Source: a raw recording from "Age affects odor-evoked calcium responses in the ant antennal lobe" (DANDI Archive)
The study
The authors image odour-evoked calcium in the antennal lobe of living clonal raider ants (Ooceraea biroi), about two weeks old (nurse-like) or two months old (forager-like), to ask whether odour coding differs with age. Ants received five general odorants, two alarm pheromones or paraffin oil solvent; odours were at 3% or 48%.

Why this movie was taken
It is one recording of that collection, not chosen for what it shows: a 60-day-old worker given 48% ethylpyrazine, a general odorant, triggered from 2.4 to 7.4 s. Two-photon GCaMP6s reports calcium in Orco-positive olfactory sensory axons in the glomeruli. Right antennal lobe; up is lateral, right is anterior. Top row: mean of 4 planes, 25-70 µm deep; bottom: mean of 4 planes, 85-130 µm. Left: fluorescence; right: dF/F against the first 3 volumes (dark grey none, brighter a rise, black a fall). 40 volumes, 1.21 s apart, 0 to 47.18 s; 0.385 µm per pixel. Only 8 of 33 planes are used, so some glomeruli are missed. Volumes are aligned in x and y only; depth shifts can give flicker or mottling, and bleaching slow dimming.

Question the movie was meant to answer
Does calcium in the antennal lobe change around the odour period, and if so where, when and for how long?

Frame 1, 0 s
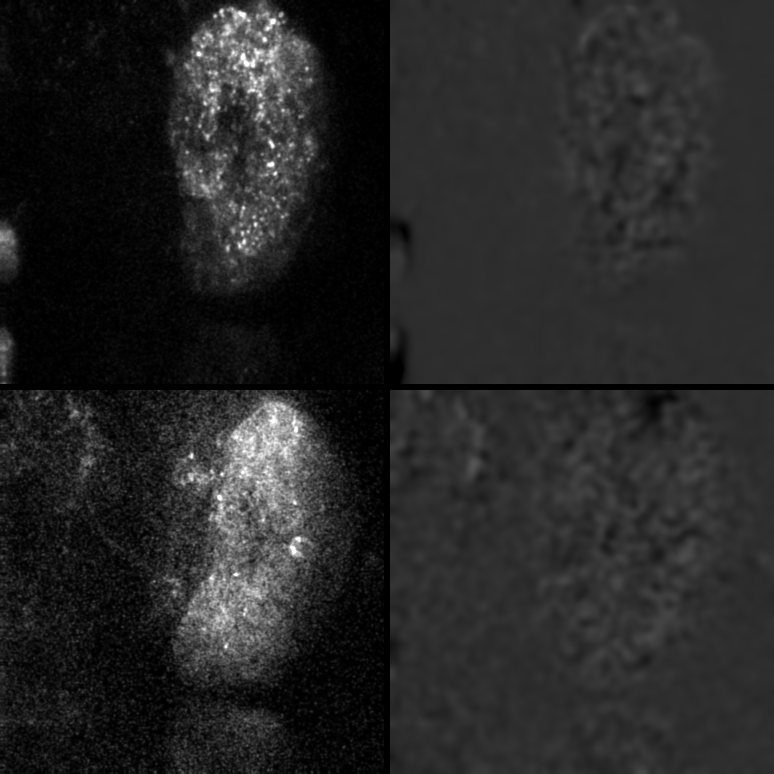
The right antennal lobe is the first relay for smell in this worker's brain. Olfactory sensory neurons in the antenna send axons here, and in insects generally, axons carrying the same receptor converge on one glomerulus, where they contact projection neurons and local interneurons. Only the Orco-positive sensory axons carry GCaMP6s, so the movie reports the lobe's input, not its output. When an odorant opens receptor-Orco channels in the antenna, spikes travel to the axon terminals, calcium enters through voltage-gated channels, and the sensor brightens. Ethylpyrazine at 48% will test which glomeruli receive that drive, and for how long.

At 0 s the odour is still 2.4 s away and the axons are at rest. Resting fluorescence fills the oval lobe at both depths, grainy with bright puncta in the superficial planes, probably axonal swellings or sensor accumulations, around a darker core that probably holds fewer labelled terminals. The deeper neuropil is dimmer and noisier, as expected where tissue scatters light. The dF/F shows only weak mottling and no glomerulus-sized rise, though this volume helps define its own baseline, so ongoing activity is not excluded. Dark rims on bright bodies at the posterior edge suggest slight tissue movement rather than falling calcium.

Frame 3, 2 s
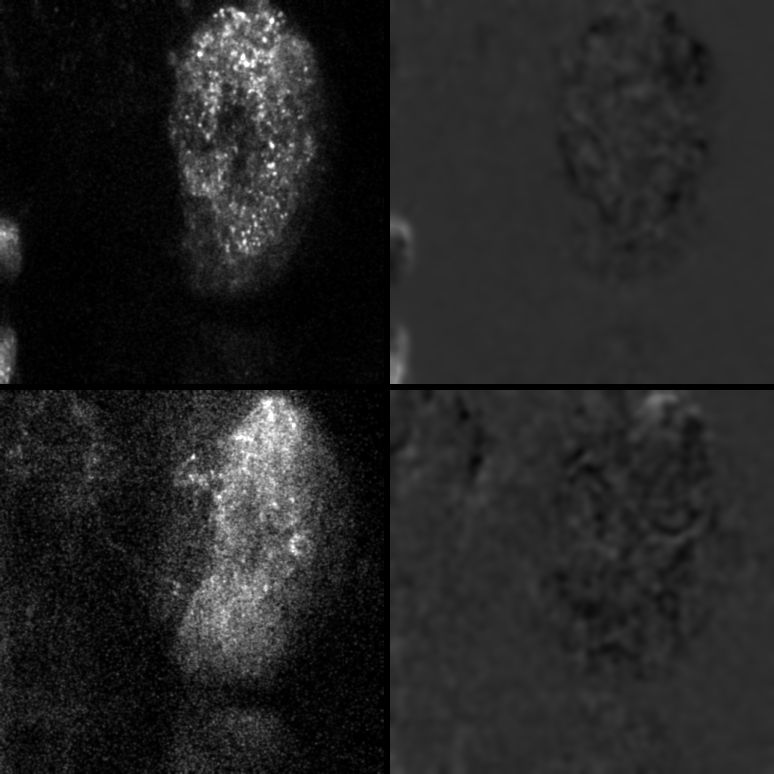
The sensory axons show no odour-evoked calcium rise yet. This volume begins just as the odour valve is triggered, so ethylpyrazine may not have reached the antenna; it must still travel down the tubing, bind receptors and drive spikes before GCaMP6s in the terminals can brighten. No glomerulus-sized patch rises at either depth.

The lobe instead looks slightly darker in dF/F, most along its anterior-lateral flank and in the deeper neuropil. Odour suppression of resting input is possible but unlikely, because the bodies at the posterior edge and the lateral tip of the deep lobe, dark at 0 s, now have bright rims, and the deep outline and puncta have changed. The brain has probably shifted a little in depth, perhaps with muscle or haemolymph movements. As this volume is also one of the three baseline volumes, such shifts set a noise floor, and a real response should exceed it, fill a glomerulus and persist.

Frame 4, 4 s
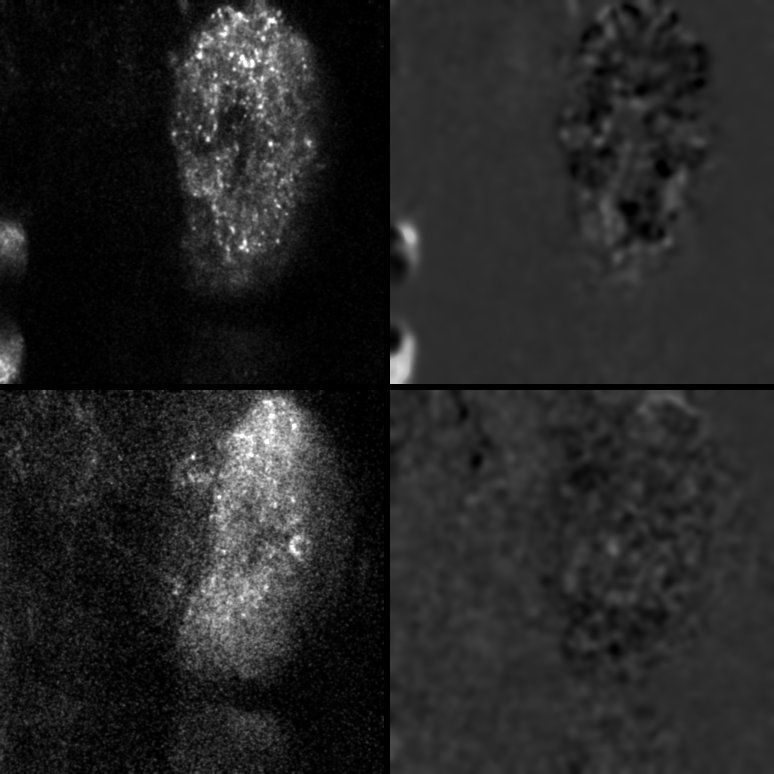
The sensory axons show no clear glomerular calcium response yet, although the odour valve has been open for over a second. Instead, the brain appears to have moved. The bodies at the posterior edge have shifted anteriorly relative to the lobe, with bright leading sides and black trailing patches in dF/F, and the superficial puncta have rearranged. Dark and pale patches now interleave across that neuropil, as expected if puncta leave and enter the imaged planes. This volume is also the first outside the baseline, so displacement shows more strongly.

Two faint superficial rises, in the posterior-medial part and along the anterior flank, sit beside equally strong losses. The anterior-flank patch also brightened at 1 s, before the valve opened, which favours movement over calcium entry. In the central deep neuropil a pale spot only about 5 µm across has risen by roughly 40%, and the deep lateral tip stays bright, as it did at 2 s.

The central spot could be early input to a few terminals, but another recording of this ant, given 3-hexanone, showed its first clear glomerular rises only at 5-6 s, and similar small flecks before them. Ethylpyrazine may still be reaching the antenna; a rise that persists and fills a glomerulus would argue for a response.

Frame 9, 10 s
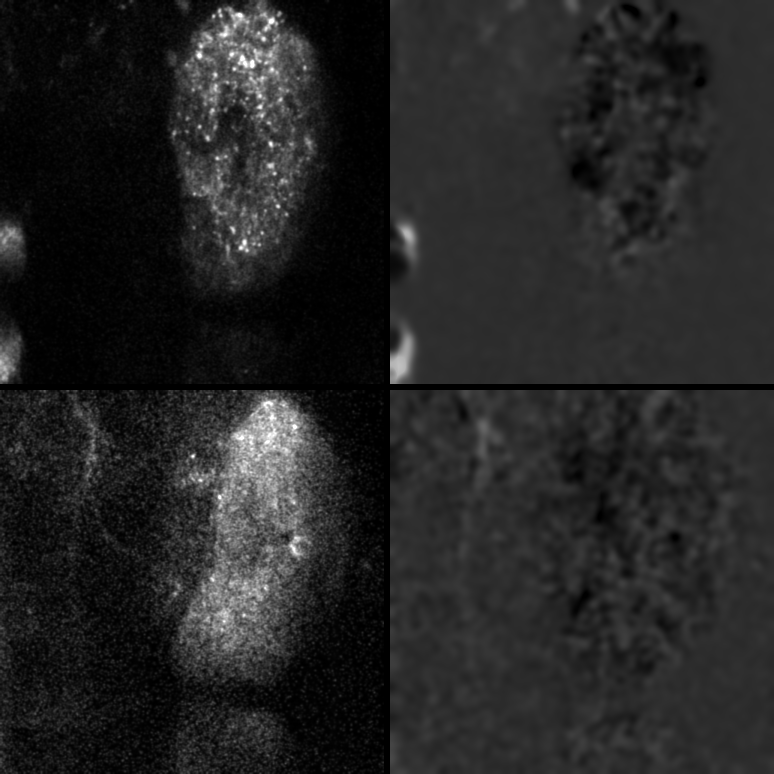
The sensory axons passed through the whole odour period without a lasting glomerular calcium rise in the sampled planes. The two faint superficial candidates at 4 s did not hold. The small pale spot in the central deep neuropil was still about 30% up at 5 s but nearly gone by 6 s and back at baseline by 7 s, with the valve still open. Strong drive lasts longer in this ant: in its 3-hexanone recording, deep glomeruli more than doubled in brightness and stayed raised for tens of seconds.

The superficial lobe instead darkens along its posterior edge, by nearly a fifth at 10 s, and its anterior-lateral flank stays dark. Odour inhibition of ongoing input is possible, but depth displacement, with some bleaching, fits better, because the posterior bodies remain displaced.

Outside the glomeruli, a faint haze posterior to the superficial lobe, which appeared with the shift at 4 s, stays about half again as bright as at baseline, and a thin fibre behind the deep lobe brightens from about 6 s to roughly 15% above baseline at 7-10 s. The timing would suit calcium entry in labelled processes, but the fibre and haze may equally have moved into focus; the movie does not separate these.

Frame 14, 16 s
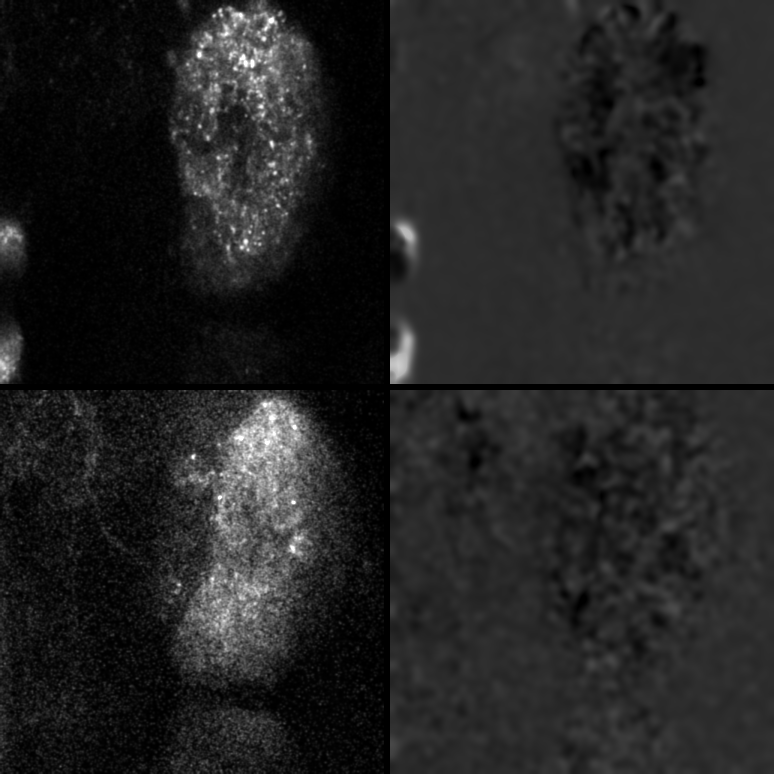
The sensory axons show no delayed or offset calcium response in the sampled planes: almost 9 s after the odour valve closed, no glomerulus-sized rise has appeared at either depth. A late rise would have suggested slow odour clearance or rebound firing. This matters because in another recording of the same ant, also given 48% ethylpyrazine, a deep anterior-lateral glomerulus began to brighten at about 10 s and was about a third above baseline by 16 s; the corresponding place here stays within several percent of baseline.

The superficial terminals stay below baseline along the posterior edge and the anterior-lateral flank, where the dark patch is now solid. Lasting inhibition of resting input could do this, but depth displacement, perhaps with bleaching, remains likelier, because the posterior bodies are still shifted. A C-shaped rim of bright terminals in the anterior deep lobe keeps its form.

The fibre behind the deep lobe fades from about 11-12 s and is about 24% below baseline at 16 s, while a finer strand running toward the lobe stays visible. Decaying calcium would more simply return to baseline; a fibre leaving focus can fall below it.

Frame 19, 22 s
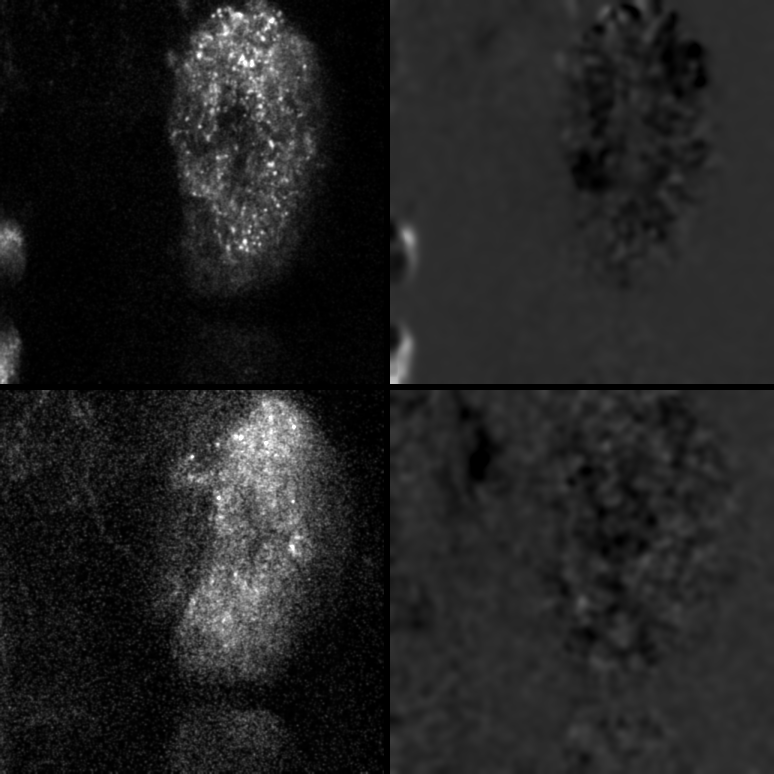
The sensory axons remain without a glomerular calcium rise nearly 15 s after the valve closed. Dark clusters in the deep neuropil change place from one volume to the next, including one on its posterior-lateral side at about 17 s that breaks up by 18 s, so they are no more than flicker.

The superficial terminals still read about 10% below baseline on average, but unevenly: the posterior-edge loss is a compact patch, while the anterior-lateral flank stays dark. Inhibition confined to a few glomeruli could look like this, yet losses that outlast the pulse by this much fit displacement, perhaps with bleaching, better.

Several changes point to a slow second shift of the tissue. The fibre behind the deep lobe falls from about 15% to more than 40% below baseline and its finer strand also fades by 22 s. Over the same seconds the haze posterior to the superficial lobe returns to baseline, the bright rims of the posterior bodies thin, and a small point at the extreme lateral tip begins to brighten. Falling calcium in a labelled process could dim the fibre and haze, but movement explains all of these together.

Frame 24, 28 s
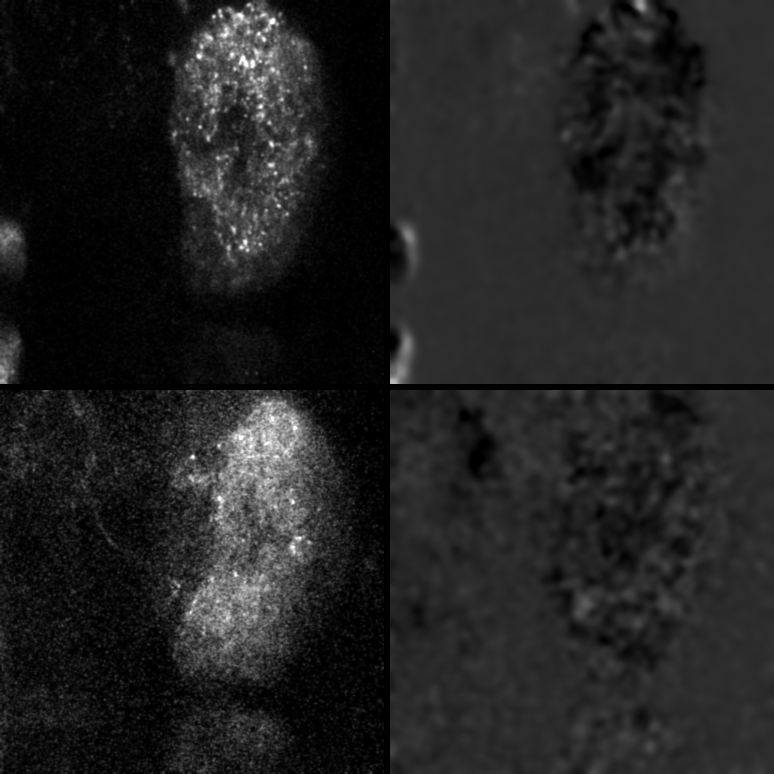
The sensory axons still show no odour-locked calcium rise, now about 20 s after the valve closed. A small pale spot in the posterior-medial deep neuropil, about 5 µm across, stands roughly 25% above baseline at 28 s. It also appeared at 22 s, but it weakened in between and is smaller than a convincing glomerular response.

The superficial terminals rearrange abruptly between 24 and 25 s. Dark patches deepen, yet pale ones appear between them along the anterior flank and posterior-medial part, so the lobe's average brightness hardly changes. The pattern resembles the one at 4 s, with the odour now long gone, which favours the brain revisiting the same depth over a drop in axonal firing. By 28 s the darkest patches have softened. The small point at the extreme lateral tip brightens strongly by 25 s and remains bright beside dark arcs, as expected where an edge has shifted.

The finer strand behind the deep lobe fades at 25 s and is sharp again by 28 s, while the dark patch beside it persists, so the tissue probably shifts back and forth in depth.

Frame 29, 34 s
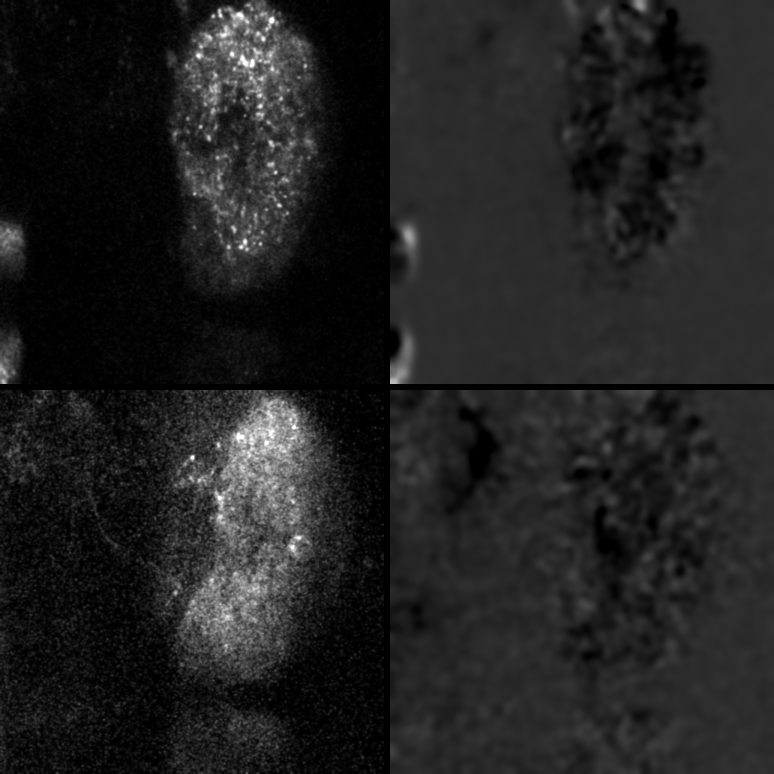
The sensory axons still show no glomerular calcium rise, now almost 27 s after the valve closed. The pale spot in the posterior-medial deep neuropil holds at roughly 20% above baseline from 28 to 33 s and weakens by 34 s. Its fixed place could reflect weak spontaneous input to a few terminals, or puncta that drifted into focus; it is small, and nothing links it to the odour.

The main change is in the central deep neuropil, where the loss is small at 30 s, diffuse at 31-33 s and an elongated dark patch by 34 s. Reduced axonal calcium there is possible, but the average loss over this region stays similar while its outline changes. The dark patch behind the lobe also grows a medial tail at 29-30 and 34 s and partly loses it between. These changing outlines favour the brain shifting back and forth in depth. The superficial terminals stay below baseline, most strongly along the anterior-lateral flank, at about 20% down.

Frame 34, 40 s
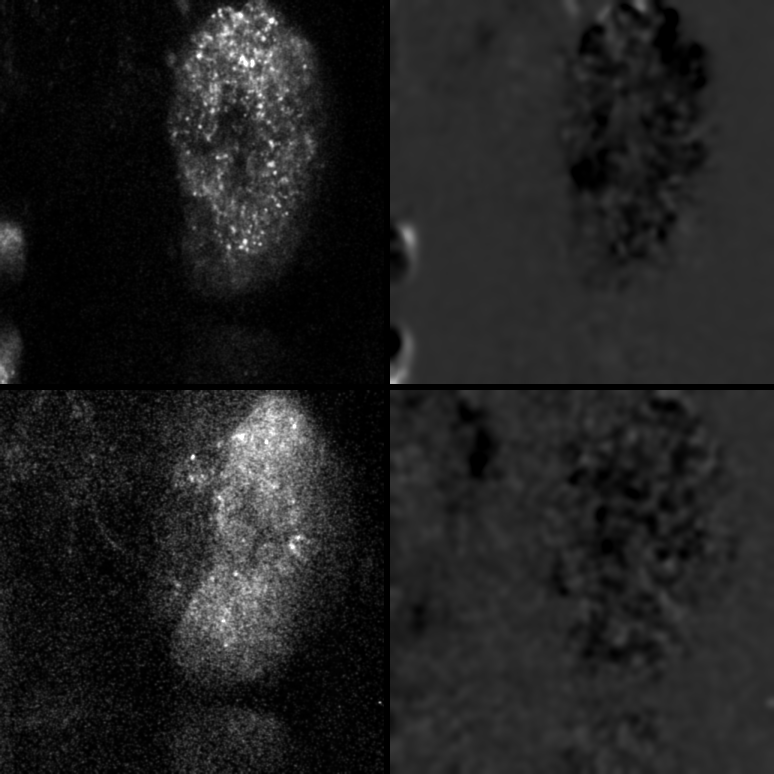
The sensory axons still show no glomerular calcium rise at either depth, about 32 s after the valve closed, so a very slow or delayed response to ethylpyrazine is unlikely in the sampled planes. The pale spot in the posterior-medial deep neuropil does not stand out at 40 s, which weakens the idea of spontaneous input at a fixed site.

The superficial terminals change most, in a single step at 36 s. The posterior-edge loss, which had eased at 35 s, deepens and dark patches spread through the lobe, which falls from about 12% to 14% below baseline on average. The pattern is close to that at 25 s, so the brain has probably returned to the same displaced depth; axons falling silent together would not be expected to redraw the same mosaic.

The central deep loss does not grow into a glomerulus-shaped patch. It contracts by 35 s, lengthens again at 39 s and by 40 s is broken into small dark clusters across much of the lobe. Such a changing outline fits puncta moving through focus, with bleaching probably adding a diffuse loss, better than sustained inhibition of one axon group. The dark patch behind the lobe also narrows and largely loses its tail.

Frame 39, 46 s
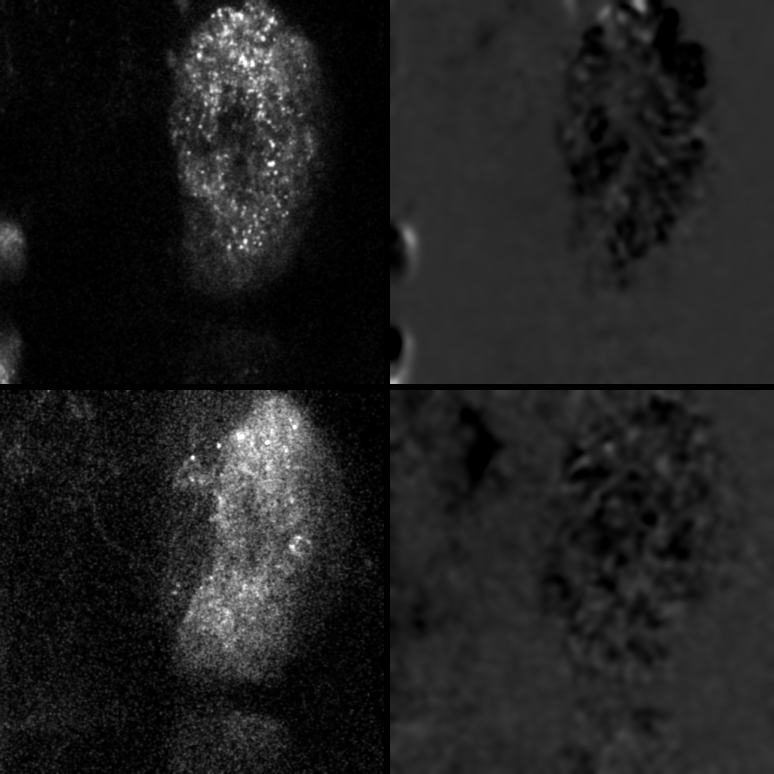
The sensory axons near the end of the recording much as they passed through the odour pulse, with no glomerulus-sized calcium rise that can be tied to ethylpyrazine, now almost 39 s after the valve closed. At the lateral tip of the superficial lobe, the small point that brightened at 22-25 s is still bright, and a second one beside it is stronger at 46 s. Both are small and border strong losses, so terminals or an edge shifting through focus explain them better than late calcium entry.

In the central deep neuropil, a dark patch gathers at 41 s, loosens, returns at 44 s and disperses again, too erratic for sustained inhibition. The fibre behind the lobe stays more than half below its baseline brightness and its finer strand fades too, so the brain is probably still moving in depth.

Ethylpyrazine therefore evoked no detectable input here. A generally unresponsive ant is unlikely, because its 3-hexanone recording shows strong rises in the same deep lobe and its other ethylpyrazine recording a weaker, later one. Weak responses hidden by movement, unsampled glomeruli, Orco-negative neurons, adaptation or failed odour delivery remain possible; this recording alone cannot separate them.

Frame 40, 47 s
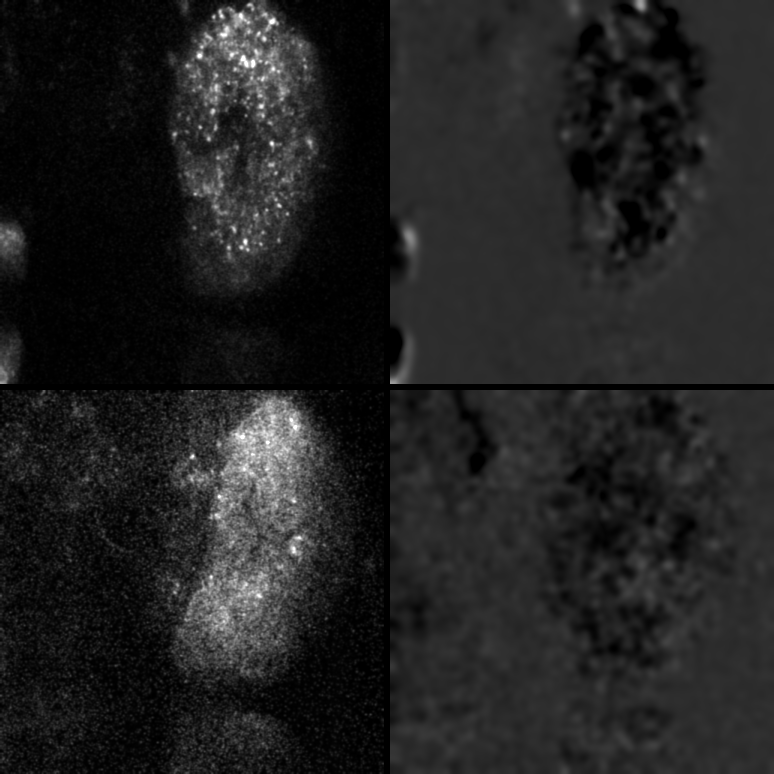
The sensory axons finish without a glomerular calcium rise, almost 40 s after the valve closed. At the lateral tip of the superficial lobe, one of the two bright points vanishes within one volume while the other stays. GCaMP6s can decay nearly that fast, but the losses around it were rearranged at the same time, so terminals moving through focus remain the better explanation.

The superficial terminals darken further across the centre, but those along the anterior flank brighten back to about baseline and the lobe's average falls by only about 1%. The resulting mosaic closely resembles those at 25 and 36 s, and the step itself resembles the one at 4 s. A drop in axonal firing would not explain simultaneous gains and losses in a repeated pattern; a depth shift that the brain keeps revisiting would. In the same step the broad dark patch behind the deep lobe narrows to a strand ending in a knob as the fibre partly recovers. A faint pale area in the medial half of the deep neuropil is no stronger than the surrounding mottling.

This last volume leaves the answer unchanged: no detectable odour-evoked input in the sampled planes.

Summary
Olfactory sensory axons carry odour signals from the antenna into the glomeruli of the antennal lobe. When spikes reach their terminals, calcium enters and GCaMP6s brightens, so the movie reports the lobe's Orco-positive input. At 0-2 s the resting axons filled the lobe, punctate superficially and smoother at depth. No glomerulus-sized rise followed the trigger at 2.4 s: two faint superficial candidates at 4 s did not hold, and a pale deep spot about 5 µm across, some 40% up at 4 s, was nearly gone by 6 s. No offset or late response appeared up to 47 s.

Instead, the superficial terminals sank gradually to about 14% below baseline, mainly along the posterior edge and anterior-lateral flank, and the deep ones to about 10%. A nearly identical mosaic of gains and losses returned at 25, 36 and 47 s, resembling the one at 4 s, so the brain probably kept revisiting the same displaced depth, with some bleaching. The posterior bodies moved, and a fibre and haze behind the lobe brightened and then faded. Reduced axonal calcium cannot be excluded.

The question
No odour-locked calcium rise is visible in the glomeruli at either depth, during the pulse or afterwards, so there is no responding place or duration to report. The volumes from 4 to 10 s cover the pulse and just after; those up to 47 s argue against a delayed response. The two superficial candidates at 4 s belong to a pattern that recurred without odour. The losses continue long after the valve closed, and a recording of another ant given 3% ethanol dims by a similar amount, so they are weak evidence for inhibition.

Other recordings make the negative more informative. In this same ant, 3-hexanone more than doubled the brightness of deep glomeruli from about 6 s, and another 48% ethylpyrazine trial raised a deep anterior-lateral glomerulus by up to about 50%, starting near 10 s; in a second ant ethylpyrazine more than tripled a similarly placed glomerulus. The corresponding place here stayed near baseline. The ant could therefore respond and strong input would have been seen, but weak or brief responses, unsampled glomeruli, adaptation and failed odour delivery remain possible. One trial cannot say how this ant codes ethylpyrazine.

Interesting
1. A fibre behind the deep lobe brightened by about 15% at 7-10 s, and a haze posterior to the superficial lobe by about half from 4 to 16 s, before both faded. In this ant's 3-hexanone recording the same fibre and haze brightened more, peaking near 11 s. They could be labelled processes with odour-evoked calcium, or tissue moved into focus by a reaction to the odour. The timing is suggestive; the cause is uncertain, because nearby bodies move too. Solvent trials and a calcium-insensitive red marker would separate these.

2. The superficial axons are strongly punctate over most of the lobe, but its medial end is dimmer and smoother (0-47 s). The difference is clear; its cause is not. It could reflect fewer Orco-positive terminals, different terminal architecture or simply optical depth. Orco and synapsin staining with glomerular reconstruction would test this.

3. A C-shaped bright rim about 8 µm across near the anterior edge of the deep lobe keeps its form throughout and does not respond here, yet a rim at this place brightens to 3-hexanone in the same ant, so it probably contains working sensory terminals. In honeybees and flies these fill the outer cortex of a glomerulus and leave its core free (PMC3807565), so it may be one small glomerulus cut through its middle. That identity is a guess; a fine depth stack with synapsin staining would test it.

